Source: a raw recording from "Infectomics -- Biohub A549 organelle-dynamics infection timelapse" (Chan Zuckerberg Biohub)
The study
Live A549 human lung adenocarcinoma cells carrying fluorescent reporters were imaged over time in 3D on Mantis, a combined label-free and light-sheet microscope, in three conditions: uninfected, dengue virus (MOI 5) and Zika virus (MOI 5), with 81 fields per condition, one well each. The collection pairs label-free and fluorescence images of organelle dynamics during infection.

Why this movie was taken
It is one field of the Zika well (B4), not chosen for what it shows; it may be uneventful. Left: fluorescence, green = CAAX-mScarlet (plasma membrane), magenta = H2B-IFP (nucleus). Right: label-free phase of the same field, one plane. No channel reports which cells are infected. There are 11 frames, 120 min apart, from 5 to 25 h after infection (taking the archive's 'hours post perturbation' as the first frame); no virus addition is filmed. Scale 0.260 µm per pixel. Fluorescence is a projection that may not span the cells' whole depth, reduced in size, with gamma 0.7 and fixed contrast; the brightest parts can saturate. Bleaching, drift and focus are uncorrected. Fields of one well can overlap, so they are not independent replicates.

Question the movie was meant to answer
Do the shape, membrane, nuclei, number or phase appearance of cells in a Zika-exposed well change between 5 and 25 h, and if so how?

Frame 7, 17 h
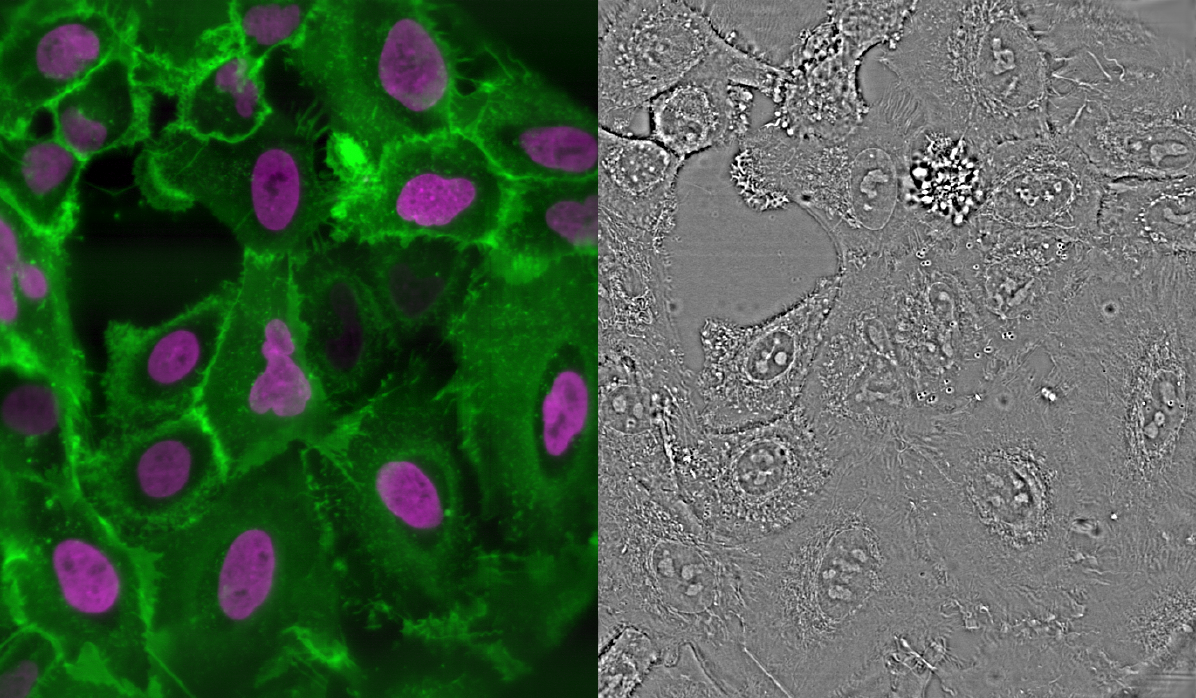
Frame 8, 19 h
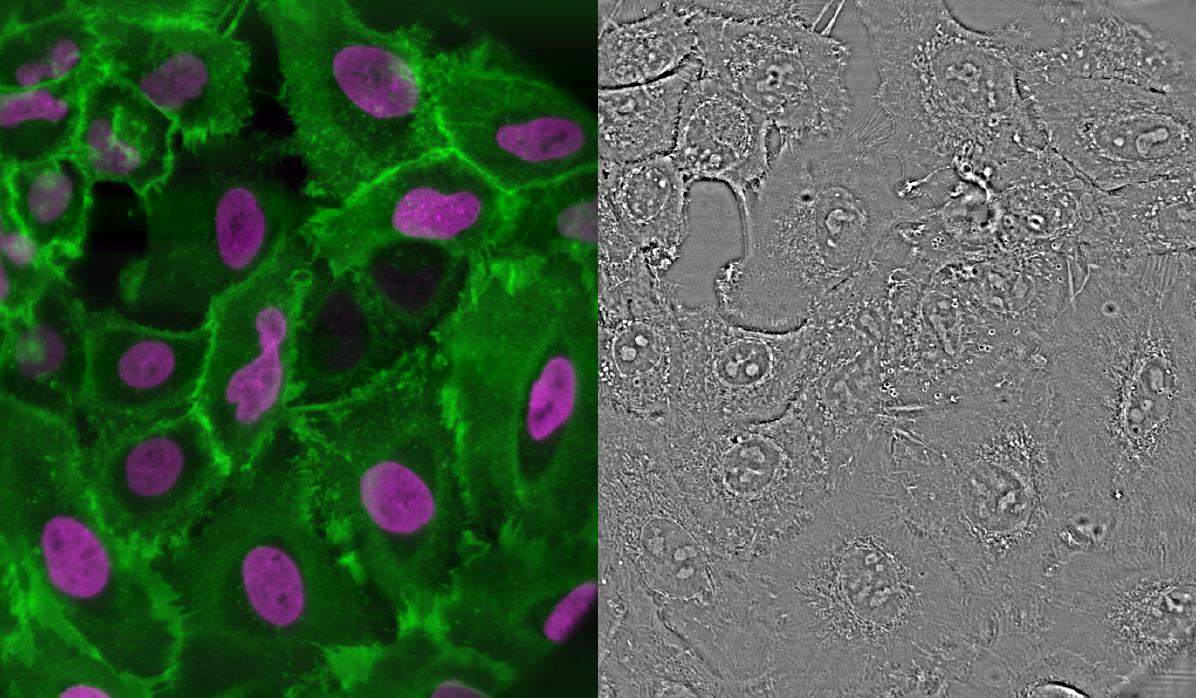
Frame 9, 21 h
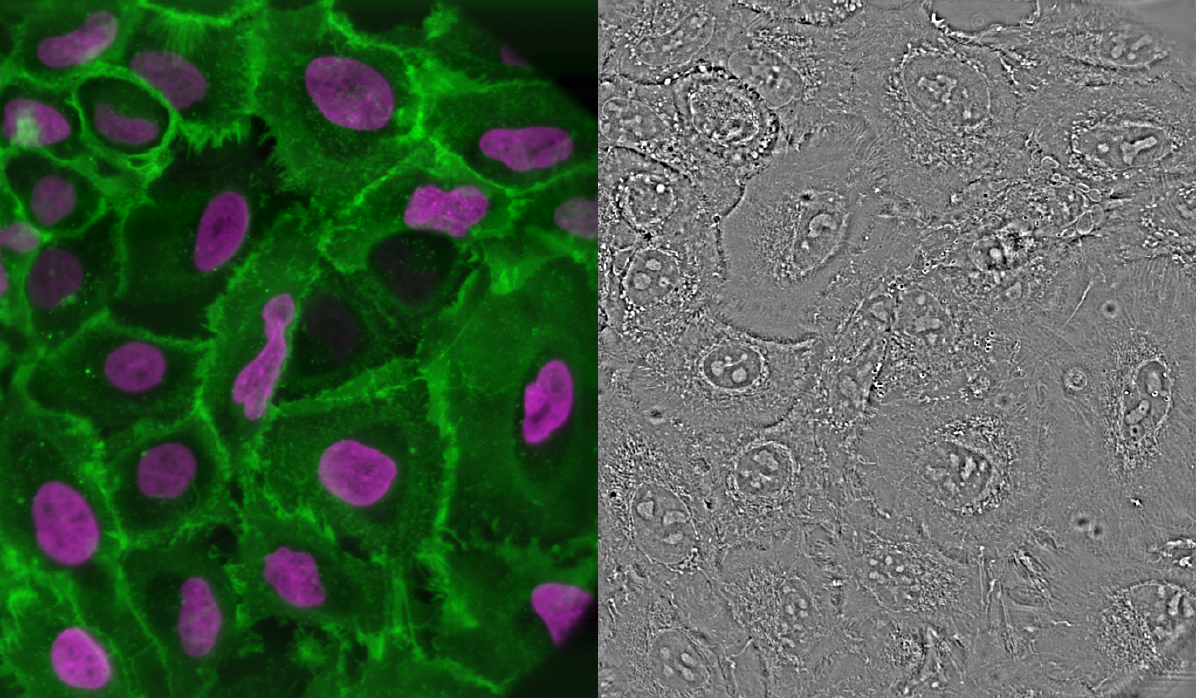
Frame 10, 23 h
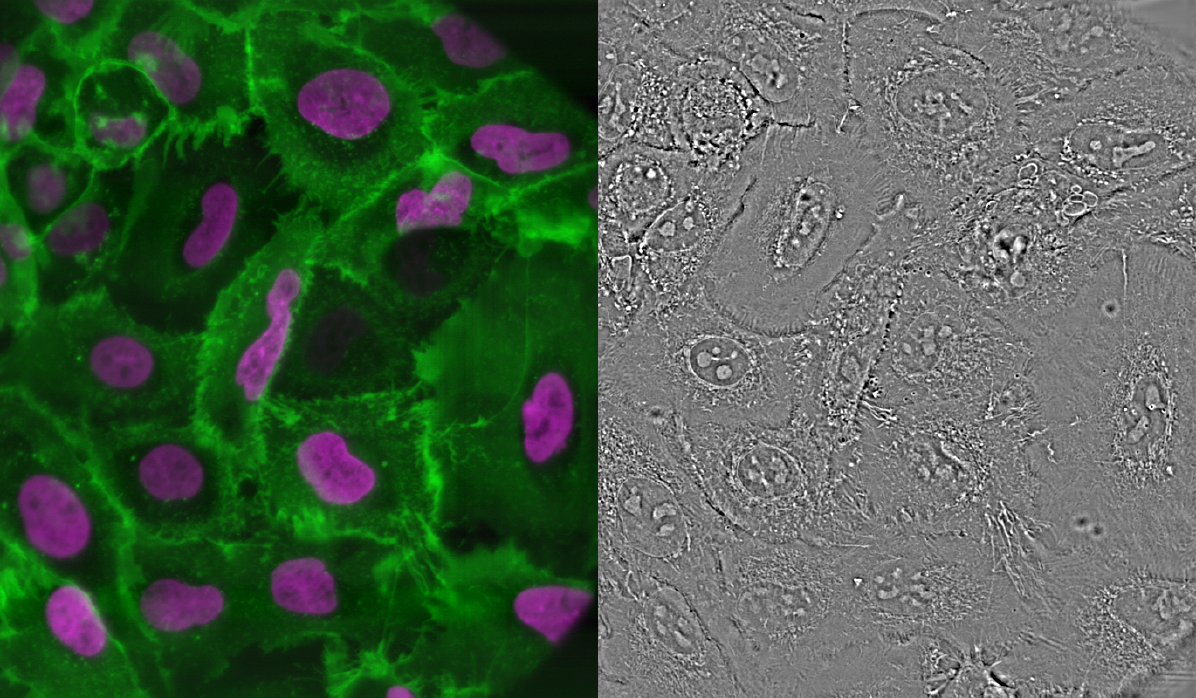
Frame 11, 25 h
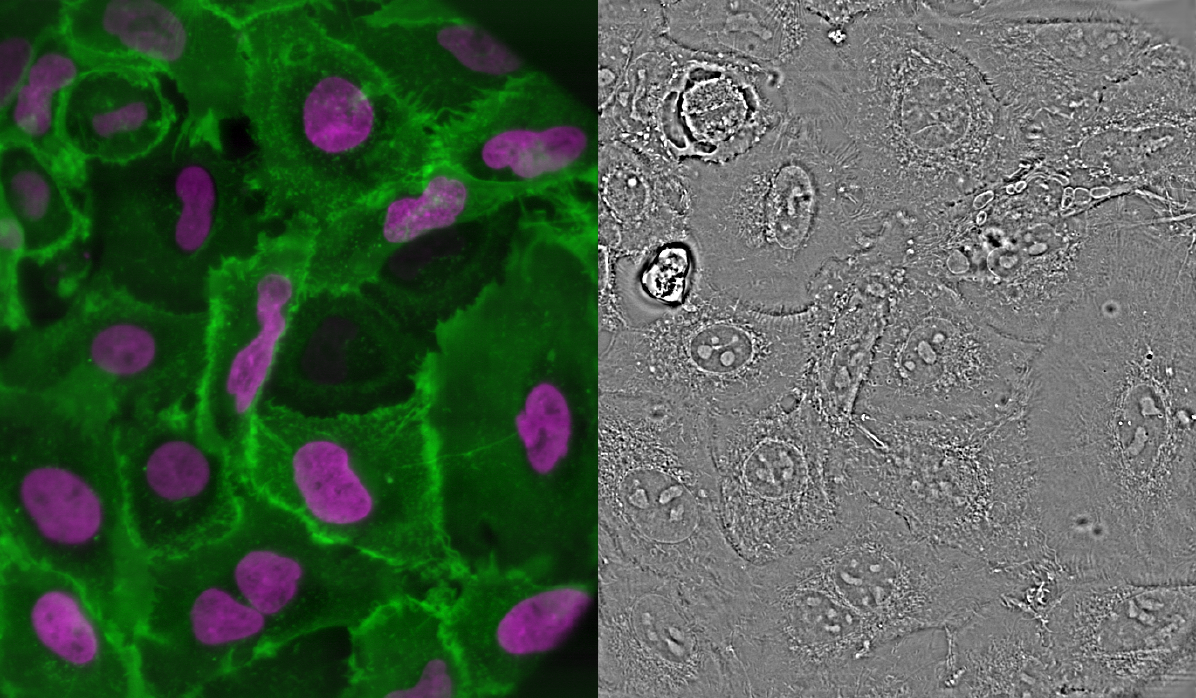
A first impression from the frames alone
A compact cell keeps a displaced nucleus for hours, then lies inside crescent-shaped spaces with a chromatin bar. At 17-19 h a compact cell here has a wedge of H2B pressed against a round granular zone. At 21 h a cell in the same place is round, with a thick CAAX-mScarlet rim and a curved nucleus. At 25 h it is strongly refractile and ringed by crescent spaces, with a central H2B bar. If these are one cell, the state lasted up to 8 h, too long for ordinary mitosis and without H2B brightening. Cell-in-cell enclosure, prolonged mitotic arrest and slow injury all fit. Under enclosure, the round granular zone could be an early inner cell or large vacuole. Identity across 17-21 h is inferred.

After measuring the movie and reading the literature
Clear crescents appear around a shrunken cell's core
In a Zika-exposed well, a compact cell keeps its nucleus beside a round grainy zone for about 6 h and then shows clear crescent-shaped spaces around that core, apparently inside its own outer membrane; similar spaces were clear in 3 cells in 2 of 3 Zika movies and in none of 3 non-Zika movies, too few to show that the virus causes them.

What could not be tested comes first: no infection or ER label, no image stack, one well per condition, and scoring by eye, not blind. The cause is therefore open.

In the main movie one crowded cell looks as the first reader described. From 17 h a compact cell here has its nucleus against a round grainy zone; at 25 h the nucleus is a short bar in a round core surrounded by clear crescents. Position, neighbours and a shrinking nucleus (149 to 94 um2) tie the cells together over 19-25 h. The 17-19 h link is weak, since area and H2B content both rise across it. Six hours is supported, eight is not proven.

A stalled division is unlikely: mean H2B drifts down and the nucleus is curved and interphase-like for hours. Part of the decline is bleaching, though one neighbour did not fade. Enclosure of one cell by another is less likely but not excluded. At 25 h the main CAAX ridge (grey 91-109) lies outside the crescents, while CAAX at the core edge is flat (48-51). The measurement detects a junction between touching cells elsewhere (138 against about 40). Against this, a faint inner oval at 21 h, a doubled rim along the top and internal CAAX patches were seen but not profiled. Phase is one plane and fluorescence a projection, so the nesting itself could be produced by depth mismatch.

The crescents recur. Two adjoining, previously spread cells in a second Zika field develop them between 21 and 23 h; one of these gives the same profile, the other is confused by its neighbour. A third Zika field has one doubtful cell. In total 3 clear cells in 2 of 3 Zika movies, none found in 2 uninfected and 1 dengue movie. That contrast could be chance, and an automatic dark-space count does not reproduce it. The displaced nucleus is not specific: an uninfected cell shows it, apparently after mitosis, and the second-field cells lack it.

I favour injury of a single cell, with spaces opening between core and outer cytoplasm. Zika is reported to cause ER-derived vacuolation, to build large perinuclear replication compartments and to round A549 cells from about 24 h. This makes a viral cause plausible, not shown. Only the arc-shaped layout was not described in the passages I read. Stacks with ER and viral labels, scored blind over all fields, would settle it.

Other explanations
1. Cell-in-cell enclosure (about 15%). For: round core ringed by crescents at 25 h; faint inner oval at 21 h, doubled rim at the top and internal CAAX patches. Against: no CAAX ridge at the core edge at 25 h and no second nucleus; two other cells acquire similar spaces in place without entering a neighbour. Not excluded: a low-CAAX inner cell, or a host nucleus outside the projected depth or among the neighbours.
2. Extracellular clefts above, below or beside the core, or a plane/projection mismatch (about 20%). For: phase is one plane and CAAX a projection, so a space can seem to be inside the rim when it is at another depth; the projection could also wash out a weak inner membrane. Against: same nesting in both profiled cells. Only the stack can decide.
3. Prolonged mitotic arrest (about 5%). For: plate-like bar at 25 h. Against: bar is 16 x 8 um with falling mean H2B and a curved interphase-like nucleus at 21-23 h. A mitotic control cell shows clumped chromosomes.
4. Virus-independent injury from crowding or imaging (cause, not structure; about as likely as the viral cause on these data). For: the cell is squeezed; one well per condition. Against: not found in 3 non-Zika movies.
5. Ordinary post-mitotic nuclear shape for the wedge. An uninfected cell shows an indented nucleus beside a round granular zone in the frame after condensed chromatin in that place. How long such shapes last in controls was not measured.

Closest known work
Nearest opened: PMC6971992 (passages), a review reporting from Monel et al. 2017 that time-lapse and electron microscopy show extensive ER-derived vacuoles and paraptosis-like death in Zika-infected cells. Same: late clear spaces in the cytoplasm. Differs: crescent layout around a core not described in the passages. Monel 2017 itself (PMC5470047) was not available.
PMC10754076 (passages): Zika gathers ER into perinuclear main replication compartments of 50-300 um2, live ER label. Same place and size class; no nuclear indentation or crescents in passages read.
PMC13517270 (passages): large toroidal Zika replication compartment next to the nucleus. Differs in cell type; no crescents in passages read.
PMC7508361 (passages): vacuolation and nuclear alterations in Zika-infected myoblasts at 48 h.
PMC9555206 (passages): vacuoles in 217 of 247 (88%) Zika-infected neural progenitors.
PMC9431523 (passages): Zika-infected A549 round up from about 24 h at MOI 1.
PMC12524069 (search opening only): entosis, the enclosure rival.
LEFT AS NEW: only the arc-shaped arrangement around a nucleus-plus-granular core, in 3 cells.

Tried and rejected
Automatic dark-space count: does not separate conditions (dengue 8 at 25 h, equal to two Zika movies; uninfected B_2_005006 14 at 5 h), so used only to choose places to inspect. Tracing before 17 h by H2B: ambiguous. Wedge nucleus as Zika-specific: rejected. Upper cell of the B_4_001005 pair: profile confused by the junction, used only as positive control. Whole-movie drift values in early frames are affected by cell movement. A first draft said three cells had been profiled and called the cell dying; both were too strong and are withdrawn.

